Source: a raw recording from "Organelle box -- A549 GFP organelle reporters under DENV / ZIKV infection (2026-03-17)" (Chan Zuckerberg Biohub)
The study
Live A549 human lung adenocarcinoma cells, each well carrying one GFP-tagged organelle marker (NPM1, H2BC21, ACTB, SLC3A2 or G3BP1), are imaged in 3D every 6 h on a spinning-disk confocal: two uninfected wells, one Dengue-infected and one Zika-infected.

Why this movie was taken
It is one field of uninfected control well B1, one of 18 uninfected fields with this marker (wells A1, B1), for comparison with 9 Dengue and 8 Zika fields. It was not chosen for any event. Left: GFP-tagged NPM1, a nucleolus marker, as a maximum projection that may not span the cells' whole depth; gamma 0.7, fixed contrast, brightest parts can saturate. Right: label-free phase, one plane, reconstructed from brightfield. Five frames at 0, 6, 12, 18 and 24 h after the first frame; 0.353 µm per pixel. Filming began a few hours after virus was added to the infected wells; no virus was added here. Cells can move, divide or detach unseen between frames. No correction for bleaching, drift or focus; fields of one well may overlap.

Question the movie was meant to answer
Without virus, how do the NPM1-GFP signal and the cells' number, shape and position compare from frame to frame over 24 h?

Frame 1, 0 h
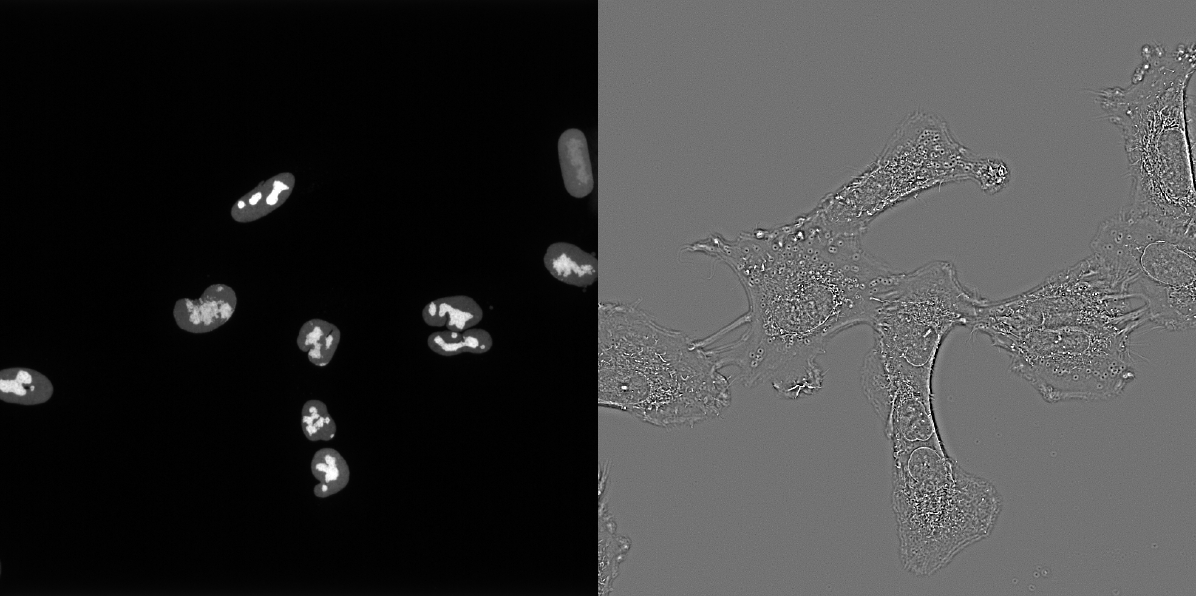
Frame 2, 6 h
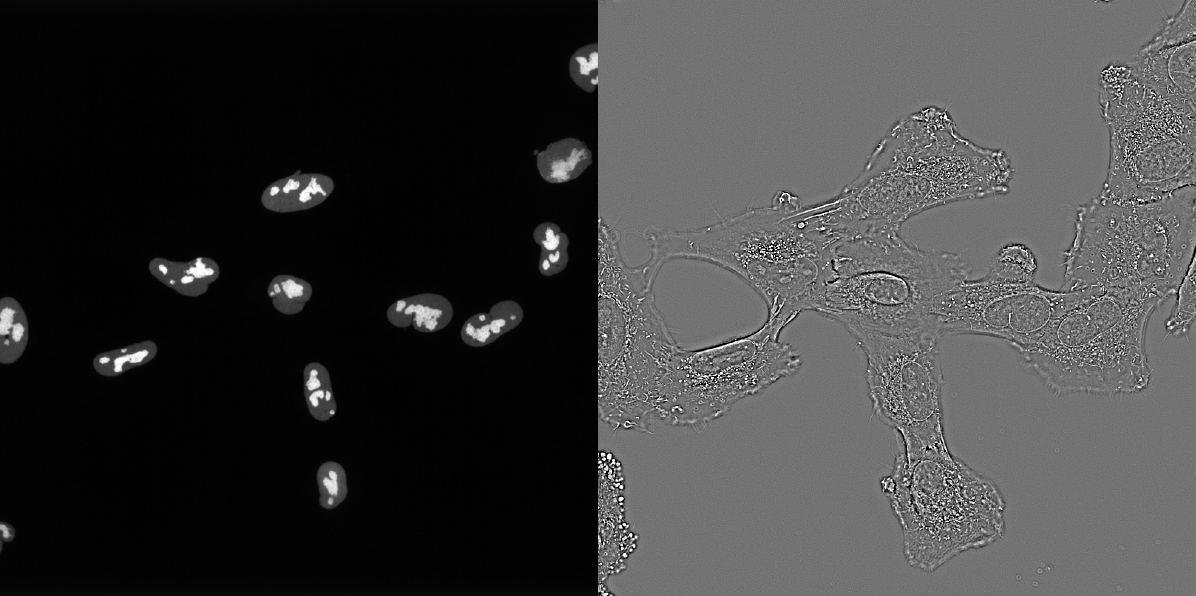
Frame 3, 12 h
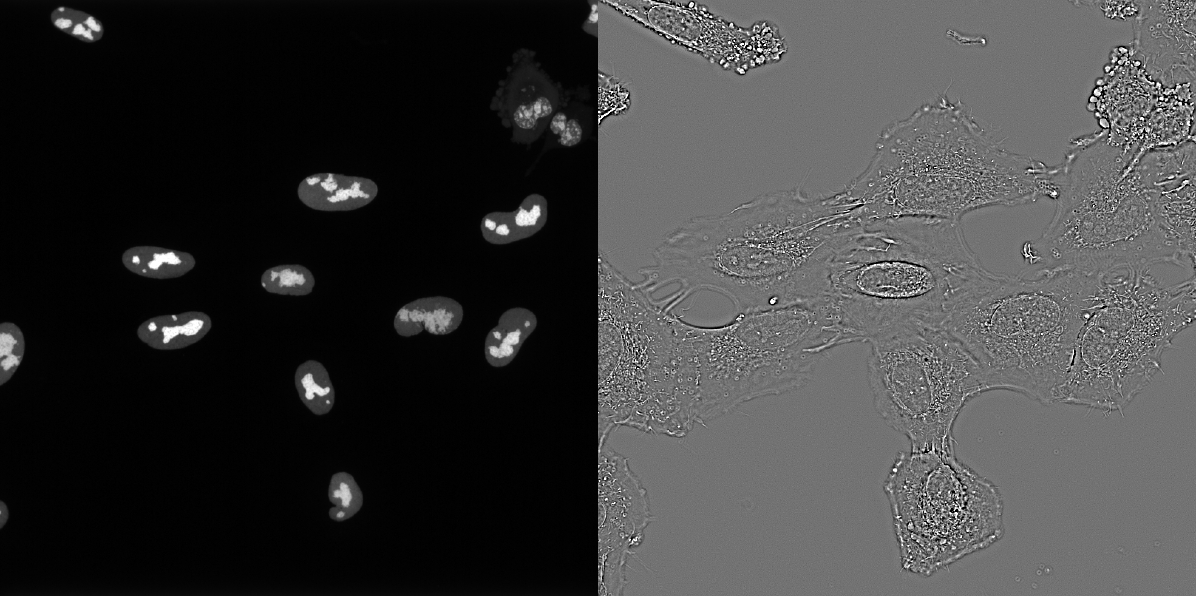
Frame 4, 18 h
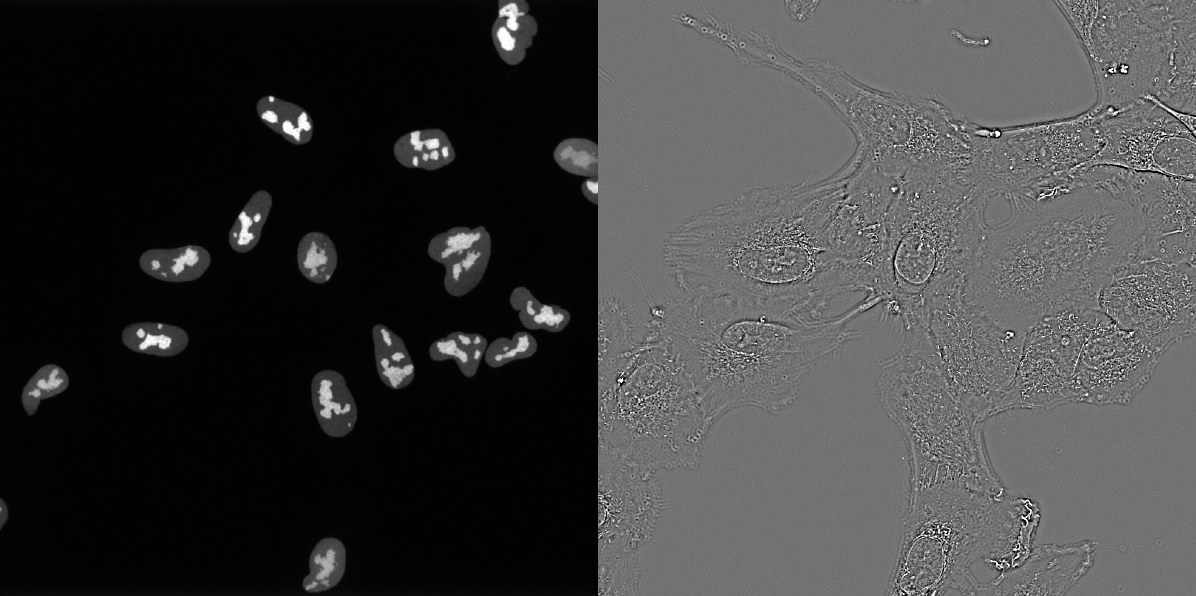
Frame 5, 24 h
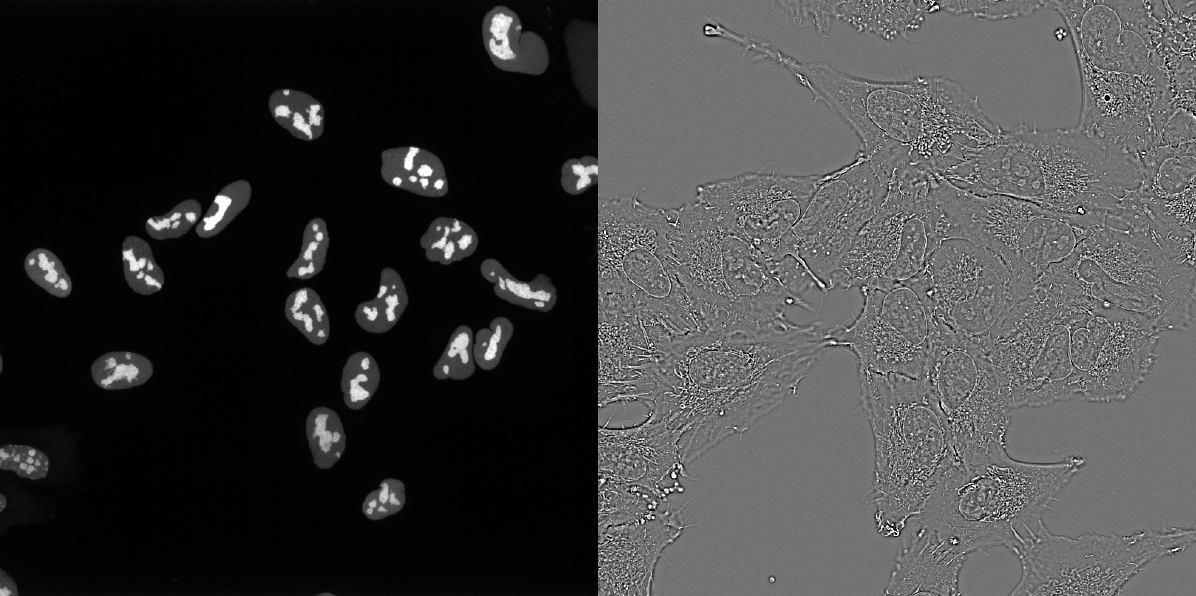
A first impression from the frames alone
Weak nucleolar NPM1 enrichment may begin more than 6 h before a division. Seen: at 0 h this nucleus holds nearly even NPM1 with a relatively bright nucleoplasm. At 6 h a nucleus in almost the same place has a distinct but frayed nucleolus, and by 12 h two nuclei with scattered foci and a faint cell-body pool lie nearby. Known: NPM1 normally leaves the nucleolus around mitotic entry, within far less than 6 h. Inference: if this is one lineage, a dispersed state was followed by partial recovery and then division. That would be a transient nucleolar state in late interphase, not the start of mitosis. The brighter nucleoplasm suggests redistribution more than loss. Alternatives are a different cell at 0 h, a nucleolus outside the projected depth, or transient nucleolar stress.

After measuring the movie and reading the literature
Weak nucleolar NPM1 persists in some uninfected cells
One nucleus had unusually weak nucleolar NPM1 at 0 h, but it cannot be shown to be the cell that later divided, and five cells followed in three other uninfected fields kept the same weak pattern for 12 to 24 h, so the early-division reading is not supported.

First, the tests that are missing: the 0 h stack and denser tracking with a cell-cycle marker cannot be had here, so whether the 0, 6 and 12 h nuclei are one lineage remains unproven.

The images themselves are real. The nucleolus-to-nucleoplasm ratio is 1.66 at 0 h, 4.77 at 6 h and about 3 in the two 12 h nuclei. At 0 h the nucleolus is a dim ragged band in a bright nucleoplasm. Blurring the 6 h nucleus gave 2.45 at most extreme, with a darker nucleoplasm, so defocus alone is unlikely. A partly missed nucleolus in the projection is not excluded.

Continuity is open in both directions. For one cell: the 13 px link is short, the totals are similar, and the cytoplasm is coarse at both times. Against: the nucleus touches the edge region, another weak nucleus is there at 18 h and an ordinary one at 24 h, and the 12 h pair has two candidate mothers.

Other uninfected fields offer a plainer account. There, and in the main field together, 45 of 340 nucleus-frames are below 2.5 and ten lie at 2.5-3.5. These repeat few cells, one to six per field per frame, and include some newly divided nuclei. Five weak cells followed by eye stayed weak in 5 of 5 cases, one for 24 h and four for 12 h. In one field two weak cells were followed by a cluster of four, which hints at inheritance, though no division was seen. Weak nuclei also occur in the Zika and Dengue movies opened. I therefore think the 0 h cell was one of this class and was replaced at the edge by 6 h (about 65%, inferred).

Results against this reading: automatic links turned ordinary in 7 of 14 cases. Two lie at the disputed edge, three look like neighbour swaps, and two are unresolved, so cells may sometimes switch. Coarser cytoplasm goes with weak nuclei clearly in two movies but poorly in uninfected2_3 (AUC 0.68).

Division gives little support to the proposal. Of three usable mothers, two were ordinary before division, one of them at both 12 and 6 h (4.72, 5.15). The third was weak (2.12) one frame before, but its earlier state and its daughters are unknown.

NPM1 moves to the nucleoplasm within minutes of oxidant stress (PMC5133708), and mutant NPM1 localises according to its ratio to wild type (PMC5383266). Stress, a variant tagged allele or a mixed subclone could each produce a weak class; none was tested, and the record does not say how the line was made.

The label 'not real' refers to the claimed pre-division sequence. What remains is a caution: weak nucleolar NPM1 occurs in some uninfected cells of this line and should not by itself be read as infection or approaching division.

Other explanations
1. One cell, transient pre-division state, as proposed (about 8%). For: the short link and the points above; one weak cell in uninfected2_3 (2.12) one frame before a newly divided pair at its place. Against: five followed cells stayed weak for 12-24 h; two mothers in uninfected1_2 were ordinary (5.15 and 4.72 at the two frames before; 4.65 one frame before). Needs dense tracking with a cycle marker: cannot be run.
2. One cell that changed state for another reason, such as passing nucleolar stress (about 15%). For: the same continuity evidence, and NPM1 release is fast in stress. Against: nothing was added; no verified switch elsewhere. Untested.
3. Late G2 or prophase at 0 h, daughters by 6 h (about 6%). For: large area, low extreme; large even nuclei elsewhere (1.51 and 1.66) look like this. Against: outline and nucleolar band remain, and the 6 h nucleus holds more signal (452) than the 0 h one (397).
4. Projection depth or focus (about 5%). Blurring the 6 h nucleus by sigma up to 8 px gave 2.45 and nucleoplasm 0.153, not 1.66 and 0.191. A partly missed nucleolus still cannot be excluded without the stack.
5. Saturation, gamma or bleaching (about 1%): the nuclei are unsaturated and same-frame neighbours are bright.

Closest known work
Nearest opened: PMC5133708. Oxidant stress moves EGFP-NPM1 from nucleolus to nucleoplasm within minutes in live cells, and W288/W290 mutation makes NPM1 nucleoplasmic. Same: weaker nucleolus, brighter nucleoplasm. Differs: treated cells, and no untreated persistent minority or division timing in the passages read.
PMC5383266 (passages): C-terminal NPM1 mutants localise according to their ratio to wild type. Same: a tagged variant could give mixed localisation. Differs: transfected, mainly cytoplasmic mutants.
PMC4032110 (passages): many nucleolar proteins are recruited to the chromosome periphery at the prophase-to-prometaphase transition; B23 is among its components. It does not report release 6-12 h earlier in the passages read.
PMC13663732 (title and abstract only, not opened): phosphomimetics disrupt NPM1 integration into the nucleolus.
Left as new, if not a line artefact: the persistent weak minority in an untreated A549 NPM1 reporter. Searches covered open titles and abstracts only, and the planned search on clonal heterogeneity could not be run.

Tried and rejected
Automatic nearest-neighbour linking as a switching rate: 7 of 14 weak links became ordinary, but 3 of the 5 away from the disputed edge look like swaps and 2 are unresolved, so no rate is claimed.
Systematic tracing of mothers: most pairs had several candidates; only 3 mothers were usable.
Coarse cytoplasm as an identity marker for the 0 h cell: rejected, because the 6 h cell is coarse too (rank 2 of 12) and the association is weak in uninfected2_3.
Blur as an explanation: did not reproduce the 0 h values.
Infected movies: used only for presence; Zika 3-8 and Dengue 0-2 weak nuclei per frame, with damaged and newly divided nuclei not separated.
Not run: raw stack, endogenous stain, cycle reporter, tag sequencing.

